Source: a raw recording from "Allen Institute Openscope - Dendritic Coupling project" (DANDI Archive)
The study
Awake, head-fixed mice, free to run on a wheel, are imaged with a dual-beam two-photon mesoscope at two depths of visual cortex. It asks whether coupling between apical dendrites and cell bodies depends on how well visual input matches predictions. Mice were habituated to Gabor-patch sequences and natural movies, whose patterns were violated in later sessions.

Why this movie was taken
It is one unselected excerpt of many sessions, so it may be uneventful. Female mouse 647715 (Rbp4-Cre;Camk2a-tTA;Ai93, 159 days), posteromedial visual area; GCaMP6f in layer 5 pyramidal neurons brightens as calcium rises with activity. Left: nominal depth 22 µm, aimed at apical dendrites. Right: 314 µm, aimed at cell bodies. Simultaneous planes, 9.5 Hz, 3 raw frames averaged per frame: 160 frames, 0 to 50.12 s. Movies, 1 s blank between: 'worms' forward 0.7-9.8 s; 'Touch of Evil' reversed 10.8-19.8 s; 'flower' reversed then forward 20.8-29.8 s, forward then reversed 30.8-39.8 s, forward 40.8-49.8 s. Wheel speed about zero (2.5 s means -1 to 1 cm/s). Motion-corrected and denoised by the authors; fixed contrast set per panel, gamma 0.7. Bright cells can ghost at the same spot in the other panel. Scale unrecorded.

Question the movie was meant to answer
Does activity in either plane change with the movies, their direction or the blanks, and do the two planes vary together?

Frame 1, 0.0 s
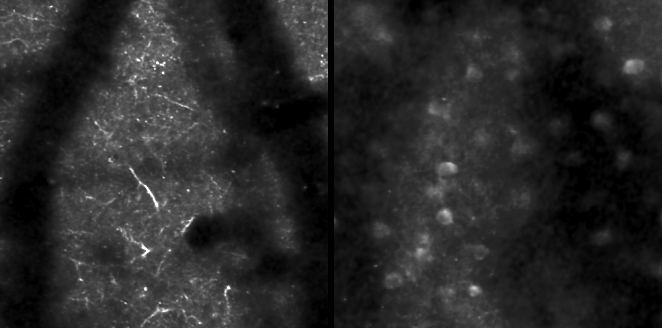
Layer 5 pyramidal neurons span the cortex: their cell bodies sit deep and collect local and feedforward input, while their apical dendrites climb to layer 1 and branch into tufts that receive much of the long-range feedback. In other work, back-propagating spikes can carry somatic firing up to the tuft, and dendritic calcium spikes can drive bursts at the soma, though the two compartments may also act partly apart. The experiment asks whether that coupling depends on how well visual input fits expectation; here, familiar and time-reversed movie clips supply the input. GCaMP6f reports calcium in both planes.

In the shallow plane, thin tuft branches and puncta fill the tissue between broad dark bands, most likely pial vessels, which contain no labelled neurons. A few short dendritic segments outshine the faint mesh, so they may hold raised calcium, or simply more indicator. In the deep plane, a handful of rounded somata stand out among dimmer ones, and the darker tissue on one side is probably shadowed by the overlying vessels. The first movie has not started and the mouse is almost still, so this is a pre-stimulus reference. One frame cannot separate activity from expression, nor link any tuft branch to a particular soma.

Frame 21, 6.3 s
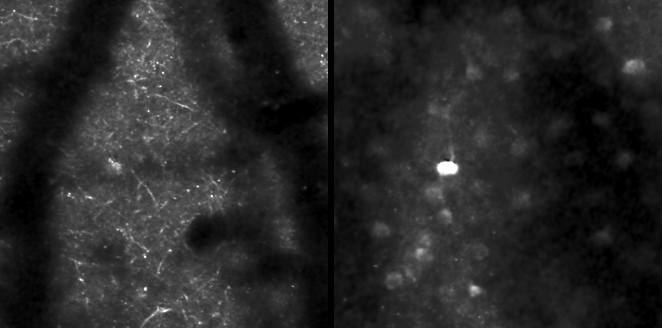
Individual layer 5 neurons fire in separate episodes, with no shared response across the population to the first movie. The dendritic segments bright at the start brighten further at 0.3 s, as a soma near one corner flares, then dim by 0.9 s but stay faintly visible, so their signal was mostly raised calcium rather than indicator. Two tuft clusters elsewhere light at 0.6 s together with another deep soma; neither cluster overlies it. The clusters fade by 1.6 s, while the soma declines over several seconds. The rise is too close to movie onset to call it evoked.

One central soma then dominates: it peaks near 2.5 s, sags, and surges again from 5.7 s. Its calcium also shows in an attached process, probably the proximal apical dendrite, consistent with repeated spiking. The shallow patch at 6.0-6.3 s lies over this soma and is probably its ghost. At 3.5 s tuft branches across a vessel light for two frames as a blurred soma near the vessel-shadowed tissue rises. The central soma is steady then, so they are unlikely to be its branches.

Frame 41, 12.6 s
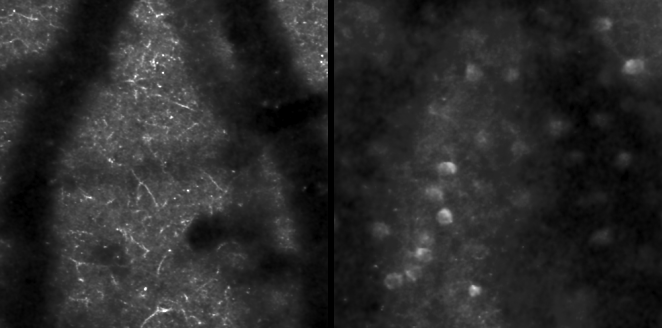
The strongest burst ends and activity passes among other layer 5 neurons, which still fire on their own schedules. The central soma falls steeply from 6.6 to 8.2 s, then settles at a moderate level. That fits spiking that slows or stops, followed by calcium clearance and GCaMP6f unbinding. The shallow patch at the same spot fades with it, which supports the ghost reading.

The neighbour just below jumps within a frame at 7.6 s, peaks at 7.9 s and has lost most of its signal by 8.2 s, probably a short burst; a small part of a tuft cluster near the top lights with it. A soma farther up fires at 7.6 and again at 8.8 s, and the corner soma that flared at 0.3 s repeats at 7.9 s, but without the dendritic segments that were bright then. Somatic firing therefore need not reach visible tuft.

At 9.8 s, as the first clip ends, several separate dendritic segments light for two frames and fade by 10.4 s, without an obvious somatic onset. This could be local tuft activity, or a cell outside the deep plane. Neither the blank nor the reversed second movie brings a shared change, although the soma third down the central column climbs slowly to 12.6 s.

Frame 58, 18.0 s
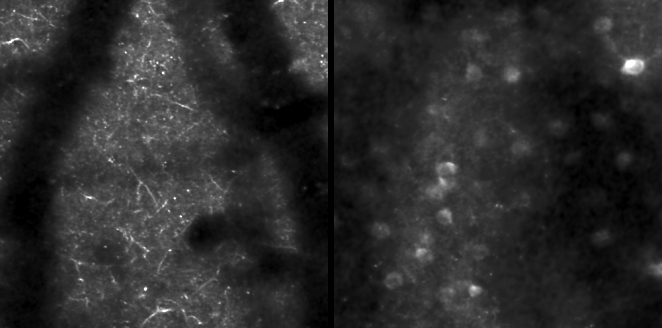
Brief events in both compartments stay spread over a few cells rather than the whole population. At 12.9 s a blurred soma in the vessel-shadowed tissue rises for about two frames, and a tuft segment in the upper field flares with it. They lie far apart, so this is not a ghost. A frame later tuft segments near the lower edge light without a somatic partner. The soma third down the central column holds its slow rise until about 15.4 s, then dims, more like sustained low-rate firing than a burst.

At 15.4 s a soma near the lower edge jumps, fading over the next 2 s. At 17.0 s a bright spot appears between the central soma and its lower neighbour, peaks at 17.3 s and partly fades by 18.0 s; it could be either cell's membrane or a dendrite passing between them. Tuft segments across a vessel rise and fade with it. The lower-edge tuft group also returns at 17.0 s, again with no soma that fits both times, so its cell may lie out of view.

At 18.0 s the soma near the upper side edge flares strongly along with its processes, suggesting a spike burst. All this falls mid-movie, so one showing cannot separate scene-driven from spontaneous firing.

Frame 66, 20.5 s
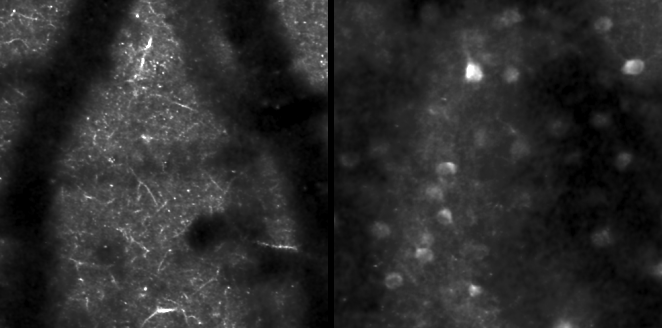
Two layer 5 neurons finish a nearly synchronous burst, then different cells fire around the end of the second movie and in the blank. The soma near the upper side edge and its neighbour both peak at 18.3 s. The neighbour has lost most of its signal by about 19.5 s, while the edge cell dims more slowly, as expected if it spiked more or longer and loaded more calcium. The shallow glow over the edge cell at 18.3 s is probably its ghost.

At 19.9 s, about 0.1 s after the clip ends, the third soma down the central column and a blurred upper soma rise, and the unmatched tuft group near the lower edge returns. At 20.5 s another upper soma jumps, lighting a process that is probably its apical dendrite, and tuft segments close to it flare. They are thin and set apart from its ghost position, which suggests real dendrite. Meanwhile the branched dendrite near the lower edge brightens from 20.2 s, as a lower-edge soma begins to rise, strongest at 20.5 s. These are two candidates for soma-tuft coactivation, but direction and shared identity remain unproven. The cluster could be spontaneous or an offset response.

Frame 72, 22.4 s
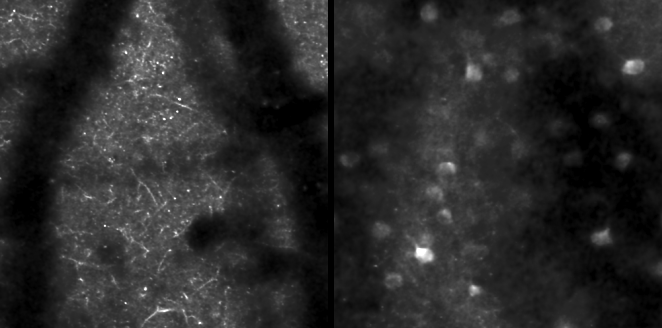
Layer 5 activity passes through different cells as the reversed flower clip begins. The upper soma's burst started in the blank and peaks at 20.8 s, then its calcium falls steadily. The tuft segments near it have lost most of their signal by 21.1 s while the soma is still bright. A ghost should follow the soma, so this supports a real dendrite, whose thin branches probably clear calcium faster.

An upper-edge soma rises at 20.8 s. The lower vessel-side soma, dark through both earlier movies, rises at 21.1 s, about 0.3 s into the clip, and peaks near 21.4 s. Four separated tuft sites, beside the rounded vessel and above it, light with it and fade by about 22.1 s. None overlies this soma, so ghosting is unlikely, and they could be branches of one tuft. Other segments near the lower edge flare at 21.4 s without a clear partner. The rest of the population does not join, so there is no shared onset response.

At 22.4 s the lower soma of the central column jumps within one frame, probably a spike burst. Only a small spot in the upper field, already brightening at 22.1 s, accompanies it; its tuft may lie outside this plane.

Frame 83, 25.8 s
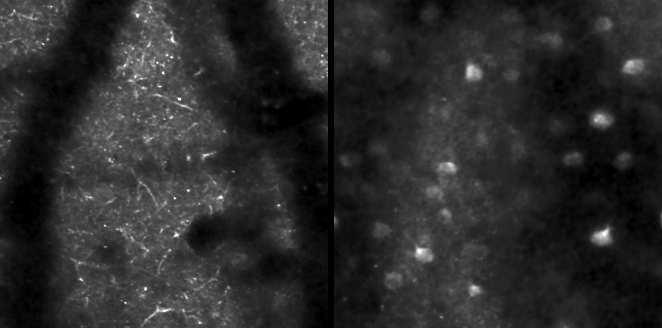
Layer 5 neurons keep firing one after another midway through the reversed flower clip, and three soma-tuft pairings recur. The upper soma brightens again at 23.0 s with the tuft segments close to it, which fade well before the soma does, as in its earlier burst. At 23.6 s the branched dendrite near the lower edge flares as the lower-edge soma rises again, just as at 20.2-20.5 s. Segments around the vessels light at the same time, with a soma left of the lower central one rising as well; that pairing is new.

The lower vessel-side soma rises at 24.3 s and again at 25.8 s, and each time the same four tuft sites beside and above the rounded vessel brighten in the same frame. Across three rises no site is left out, which favours branches of this cell, although a shared input to several cells could look alike. Two more somata in the vessel-shadowed tissue fire in turn, from 24.9 and 25.5 s, the first already fading as the second peaks. The lower central soma fires again at 24.6 s. This staggered order fits cell-specific or spontaneous drive better than a common response.

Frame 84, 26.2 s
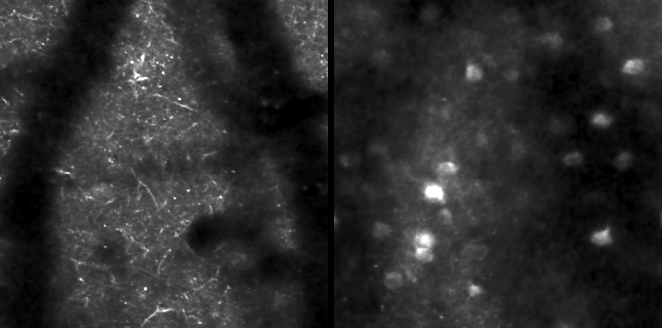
Two neighbouring layer 5 neurons in the central column fire almost together, the clearest near-synchronous somatic event since the 18.3 s pair. One soma, dim at 25.8 s, becomes the brightest in the plane within a single frame. Another, barely visible until now, lights up against the lower central soma. So fast a rise probably means a spike burst in each, through shared input or by chance. On the vessel-shadowed side, the somata that fired earlier decline.

Tuft segments flare in the same frame near the top of the shallow plane and beside and beyond the broad vessel, while several active at 25.8 s fade. The top cluster includes the patch that lit at 7.6 s with this same brightest soma, so the two may be coupled; this time much more of the cluster joins. The faint rounded patch over the brightest soma is probably its ghost. The other branches could belong to either firing cell.

The flower clip is reversed then forward; if it turns midway, near 25.3 s, this activity follows the turn, but one pass cannot show a direction response.

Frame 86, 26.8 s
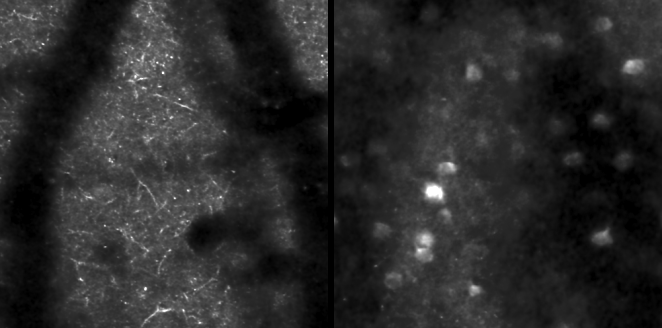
The near-synchronous firing of the two central-column neurons now splits into different time courses. The brightest soma is still near its peak at 26.8 s, so it probably spiked longer or loaded more calcium, though its signal is at the display limit and small changes are hidden. The upper cell of the touching lower pair peaks at 26.5 s and falls sharply by 26.8 s, as after a short burst. The fine process beside the brightest soma and the haze around the column, probably out-of-focus neurites, dim too.

The tuft cluster near the top and the segments beside and beyond the broad vessel all stay bright until 26.5 s, then drop together to about a quarter or less of their signal by 26.8 s. Their fall resembles the pair cell's, but the cluster also lit with the brightest soma at 7.6 s, so faster clearance from thin branches could explain it equally well. The shallow plane is otherwise near its resting level, vessel-side somata decline, and no new soma fires.

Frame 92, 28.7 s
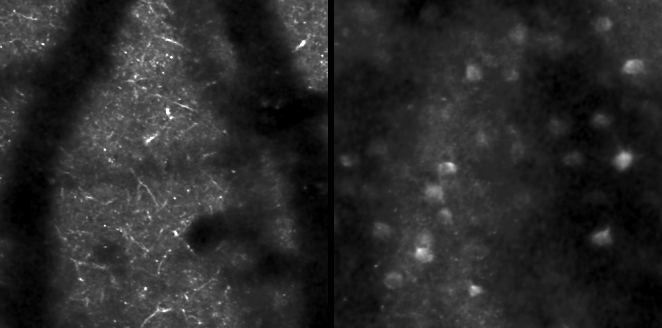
Layer 5 activity drops to isolated cells, then ends in a synchronous tuft event that coincides with one somatic burst. The brightest central soma dims steadily from 26.8 s to a moderate level by 28.7 s. This fits spiking that has slowed or stopped, with calcium clearance and GCaMP6f unbinding setting the tail. An upper-edge soma jumps at 27.1 s and decays over the next second or so, with no clear tuft partner in view.

The lower vessel-side soma makes a smaller rise at 27.7 s, and its tuft sites above the rounded vessel brighten with it, also less strongly, for the fourth time. At 28.1 s a spot right beside the rounded vessel lights and persists to about 29 s. It lies just next to that cell's own site but keeps its own schedule, having also lit at 15.4 s, so it is probably a separate dendrite of a neuron out of view.

At 28.7 s, the soma higher in the vessel-shadowed tissue jumps within one frame as at least four separated tuft segments flare, one of them across the vessel on that side. They do not overlie that soma, so they are unlikely to be its ghost. They could be branches of one tuft or of several neurons sharing input.

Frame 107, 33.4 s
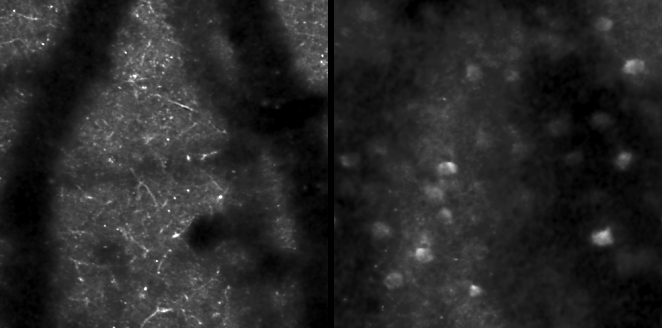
Soma-tuft pairings recur, so firing in particular layer 5 neurons looks coupled to calcium in particular tuft branches. The vessel-side soma that burst at 28.7 s dims by 30.9 s, then rises again, less strongly, at 31.8 s. The segment across the vessel on its side lights up both times, but the other segments active at 28.7 s do not visibly return. They may belong to other cells, or calcium from a weaker burst may have reached only part of one tuft.

The soma below it begins to rise at 30.6 s, in the last moments of the blank, jumps at 30.9 s and rises again at 33.4 s. Each time its tuft sites beside and above the rounded vessel brighten with it, the fifth and sixth coincidences. None lies over the soma, so ghosting is unlikely, though shared input remains possible. Because the rise starts before the clip, it is not a clean onset response.

In the blank three upper somata fire, between 29.9 and 30.6 s. One is the blurred cell that rose at 12.9 s, and the same upper tuft segment lights with it again, starting just after clip offset.

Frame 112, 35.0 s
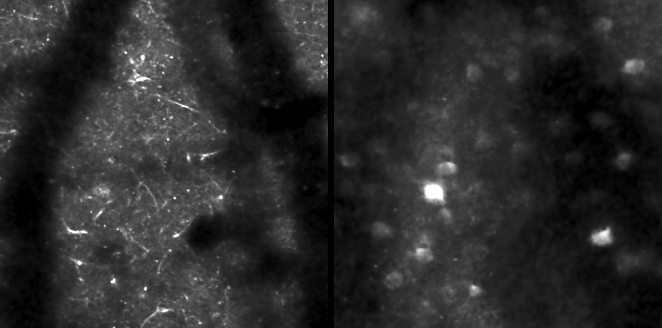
Separate layer 5 neurons burst in turn, and two soma-tuft pairings recur. The lower vessel-side soma, dimming since 33.4 s, rises again at 34.7 s, and all its tuft sites beside and above the rounded vessel, which had faded in between, return in the same frame. This seventh coincidence strengthens the case for coupling, though shared input could still drive both.

In the central column, a dim soma jumps at 34.7 s and reaches the display limit by 35.0 s, probably a strong spike burst. The tuft cluster near the top and dendrite beyond the broad vessel light up with it, as at 26.2 s. The upper pair cell, which fired too at 26.2 s, is silent now, so the cluster goes with this soma. The rounded shallow patch over it is probably its ghost.

A long dendrite and a blurred, probably out-of-focus vessel-side soma both rise at 33.7 s, peak at 34.0 s and fade, so they may be partners. More segments flare beside the broad vessel at 35.0 s, without a clear somatic match.

If the clip turns near 35.3 s, these bursts precede the turn and cannot be responses to it.

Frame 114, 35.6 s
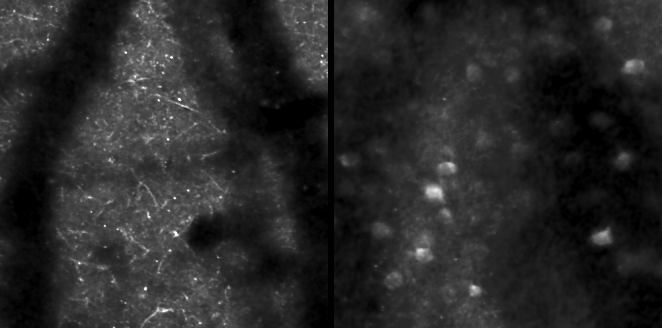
The burst in the central-column neuron ends, and no other soma visibly starts firing as the flower clip passes its likely turn near 35.3 s. Counted from its jump at 34.7 s, the soma stays near the display limit for about 0.6 s and has dropped clearly by 35.6 s, much the same course as after its 26.2 s burst. The rounded shallow patch over it fades too, as a ghost would.

The tuft cluster near the top and the dendrite beyond the broad vessel have mostly dimmed by 35.3 s, also two bright frames followed by a steep fall, as last time. Two bursts of similar size thus gave similar tuft signals, which fits coupling but does not exclude shared input. In both, the tuft falls while the soma is still bright, so thin branches probably clear calcium faster. The long segment below the cluster is back near its resting brightness.

The spot right beside the rounded vessel brightens at 35.6 s while the lower vessel-side soma keeps dimming. That soma's own tuft sites stay dark, and a companion segment lights with the spot, so this is the neighbouring dendrite that lit at 28.1 s, probably from a cell out of view.

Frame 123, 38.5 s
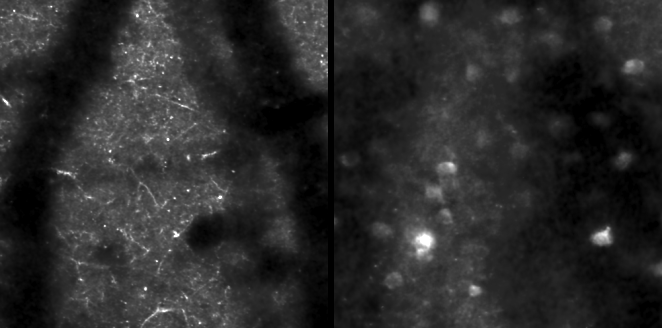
A lull in layer 5 firing ends with at least four neurons and scattered tuft branches active together, about 3 s after the flower clip's likely turn. The central soma keeps dimming, as calcium clears after its burst. Meanwhile the vessel-side soma that burst at 28.7 and 31.8 s fires again at 36.2 s and is dimming by 37.2 s. The segment across the vessel on its side lights with it for the third time, a second of its 28.7 s partners returns at about half strength, and the rest barely change. That graded return suggests a weaker burst reaching fewer branches of one tuft.

Between 37.8 and 38.5 s, the upper cell of the touching lower pair nears the display limit, two upper-edge somata brighten and the lower vessel-side soma rises again, with its tuft sites beside and above the rounded vessel for the eighth time.

Other segments flare beside and beyond the broad vessel, where dendrite also lit when the pair cell fired at 26.2 s. The top tuft cluster does not return, so it belongs with the central neuron rather than the pair cell. Shared input remains possible, and the delay argues against an immediate response to the turn.

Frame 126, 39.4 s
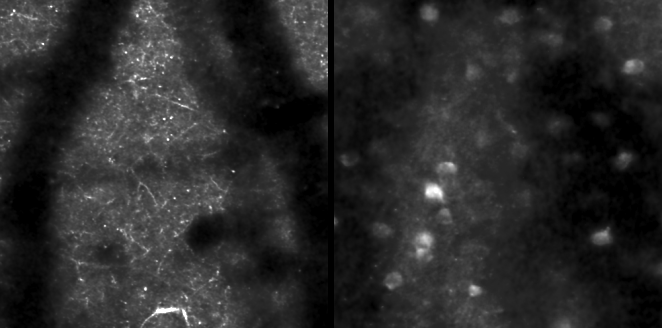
The near-synchronous episode breaks up, and firing passes to a different central-column neuron late in the flower clip. The upper cell of the touching pair stays near the display limit until 38.8 s, then falls through 39.4 s as calcium clears. The tuft segments by the broad vessel are fading at 38.8 s and nearly dark by 39.1 s. Those of the lower vessel-side soma have mostly faded by 38.8 s, while that soma is still well above its level before the rise, again suggesting that thin branches clear calcium faster.

The branched dendrite near the lower edge brightens sharply at 39.1 s and peaks at 39.4 s. The lower-edge soma, which rose with it at 20.2-20.5 and 23.6 s, rises slightly at 39.1 s and clearly at 39.4 s, a third coincidence that makes it the likely partner. The dendrite brightens first, but a small, sharply focused branch would show calcium sooner than a blurred soma, so the order does not prove that the dendrite drove the cell.

At 39.4 s the second soma down the central column jumps, probably a spike burst; the faint shallow glow over it is probably its ghost. These onsets precede the clip's end at 39.8 s, so they are not offset responses.

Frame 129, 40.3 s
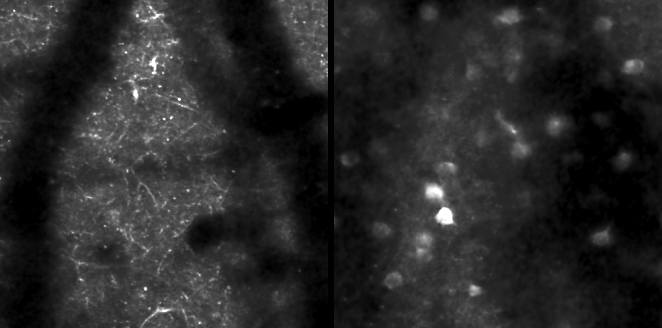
Firing passes down the central column, and further layer 5 neurons become active in the blank after the flower clip (from 39.8 s). The second soma reaches the display limit at 39.7 s, before the clip ends, and its tuft cluster near the top lights in the same frame, as at 26.2 and 35.0 s, then is dark by 40.3 s. Its neighbour below jumps at 40.0 s and rises further at 40.3 s, probably a spike burst. Across from the column, an oblique process lights at 40.0 s, followed by the blurred soma at its lower end. The process is probably that cell's apical dendrite, whose small volume would show calcium sooner. An upper-edge soma brightens too.

In the upper tuft field two segments take over at 40.0 s. One is the segment that lit at 12.9 and 30.3 s with the blurred soma in the vessel-shadowed tissue, and that soma rises again now, so it is the likelier partner. The other could go with the column cell or the oblique one. The branched dendrite near the lower edge fades with the lower-edge soma while the second soma surges. The third column soma also rose just after the 19.8 s offset, and the blurred one just after 29.8 s, hinting at offset responses.

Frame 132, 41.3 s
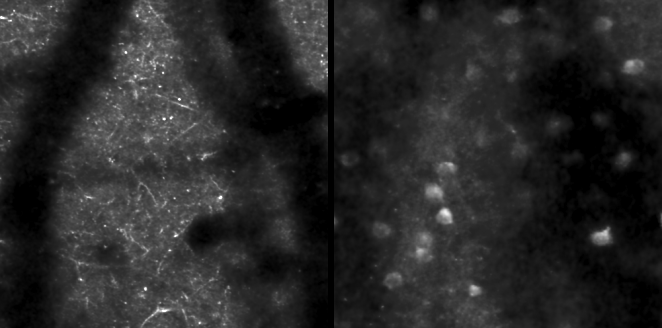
The blank-period cluster dies away, and one lower vessel-side neuron then fires about 0.5 s after the next flower clip begins (40.8 s). Both central-column somata dim as calcium clears. Of the two upper tuft segments, one fades sharply by 40.7 s and the other holds until then and drops by 41.0 s. The second follows the blurred soma in the vessel-shadowed tissue almost frame for frame, which supports that pairing, while the lower column soma is still bright. The oblique process and its blurred soma dim together, supporting one cell.

At 41.3 s the lower vessel-side soma jumps within one frame, probably a spike burst. Its tuft sites beside and above the rounded vessel brighten with it, a ninth coincidence that favours coupling over chance, though shared input remains possible. This cell also rose as the flower clip last began forward, but that rise started in the blank just before onset, and the cell has fired mid-clip too. An onset response is therefore weakly supported. The rest of the population stays quiet, so the onset evokes no shared response.

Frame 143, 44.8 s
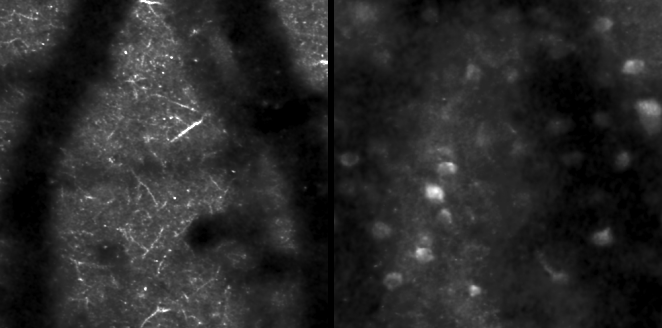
Layer 5 activity stays sparse through the first half of the forward flower clip. The lower vessel-side soma dims from 41.9 s, then rises again at 43.5 s with its tuft sites, a tenth coincidence. Its rises near 2.7 s into this clip and 2.6 s into the last one hint at scene-driven input, although the later 34.7 s rise has no visible counterpart yet.

One arm of the branched dendrite near the lower edge flares at 41.9 s. Its main part and the lower-edge soma stay at rest, so this arm may be a separate dendrite. An upper soma bursts from 42.2 s as the second dendrite beside the rounded vessel lights; that dendrite stayed dark when the same soma fired at 24.3 s, so they are probably not one cell. The second central soma rises at 43.5 s without its top tuft cluster.

From 44.4 s to 44.8 s that soma rises again, still without the cluster, as if its smaller bursts do not reach the tuft. A blurred vessel-side soma rises with a long tuft segment and dendrite at the top and across the vessel. Lower in the vessel-shadowed tissue, a curved process lights with a blurred soma at its end, probably that cell's dendrite. With several cells active, partners remain ambiguous.

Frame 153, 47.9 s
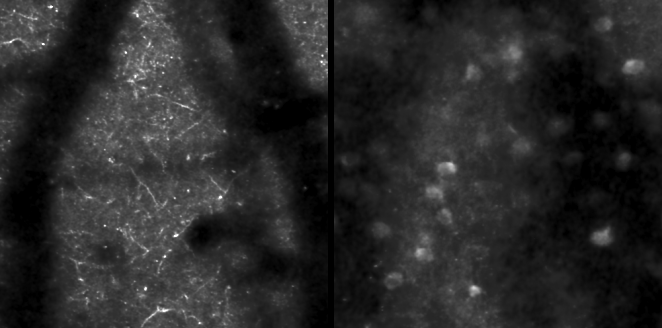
Layer 5 firing thins to a few single-cell bursts, then several neurons and tuft branches become active together late in the forward flower clip. The 44.8 s group ends quickly: the long tuft segment has mostly faded by 45.4 s, while the blurred vessel-side soma dims over about 2 s, again suggesting faster clearance in thin dendrite. A soma at the edge far from the vessel-side cells is raised from 45.4 to 46.3 s and faint by 47.0 s, and the lower cell of the touching pair flares at 46.0-46.3 s. Only a faint patch over that pair cell, probably its ghost, joins in the shallow plane.

At 47.9 s the lower vessel-side soma rises with its tuft sites beside and above the rounded vessel, an eleventh coincidence; over this cell's whole run of rises none has come without them. Two blurred upper somata brighten too. One is the cell below the oblique process, and the tuft across the vessel that lit with it at 3.5 s begins to return. Shared input remains possible. The lower vessel-side cell's 34.7 s rise found no counterpart near 44.7 s, which weakens the idea of scene-locked firing, although the two clips may differ by then.

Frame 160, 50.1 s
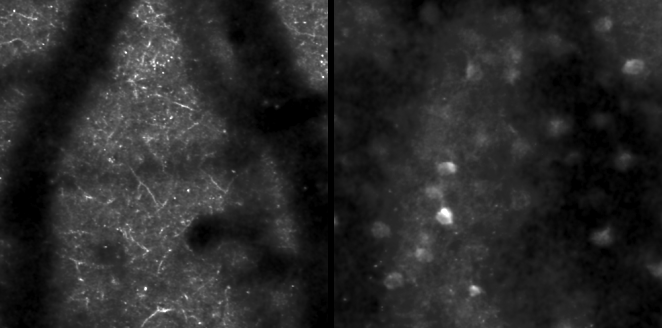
Late-clip activity peaks, fades, and gives way to one central-column burst in the final blank. The lower vessel-side soma surges at 48.2 s, probably as more spikes follow its first rise, and its tuft sites strengthen in the same frame. That graded match adds to the case for coupling. The sites have largely faded by 48.9 s while the soma declines more slowly; a spot beside the rounded vessel that stays bright at 48.5 s belongs with the second, independent dendrite there. The blurred soma below the oblique process also peaks at 48.2 s, and the tuft branch across the vessel peaks with it as at 3.8 s, a recurring pairing that no ghost explains, because they lie far apart.

After a lull, the third soma down the column starts to rise at 49.8 s, as the clip ends, and is strongly bright by 50.1 s. All three of its sharp rises have come within about 0.3 s of a clip offset (19.9, 40.0 and 49.8 s). The blurred soma in the vessel-shadowed tissue and its upper tuft segment also begin to rise at 50.1 s, as after the 29.8 and 39.8 s offsets. Neither cell rose sharply just after the 9.8 s offset, so an offset response is a hint, not a finding. The population again shows no shared response.

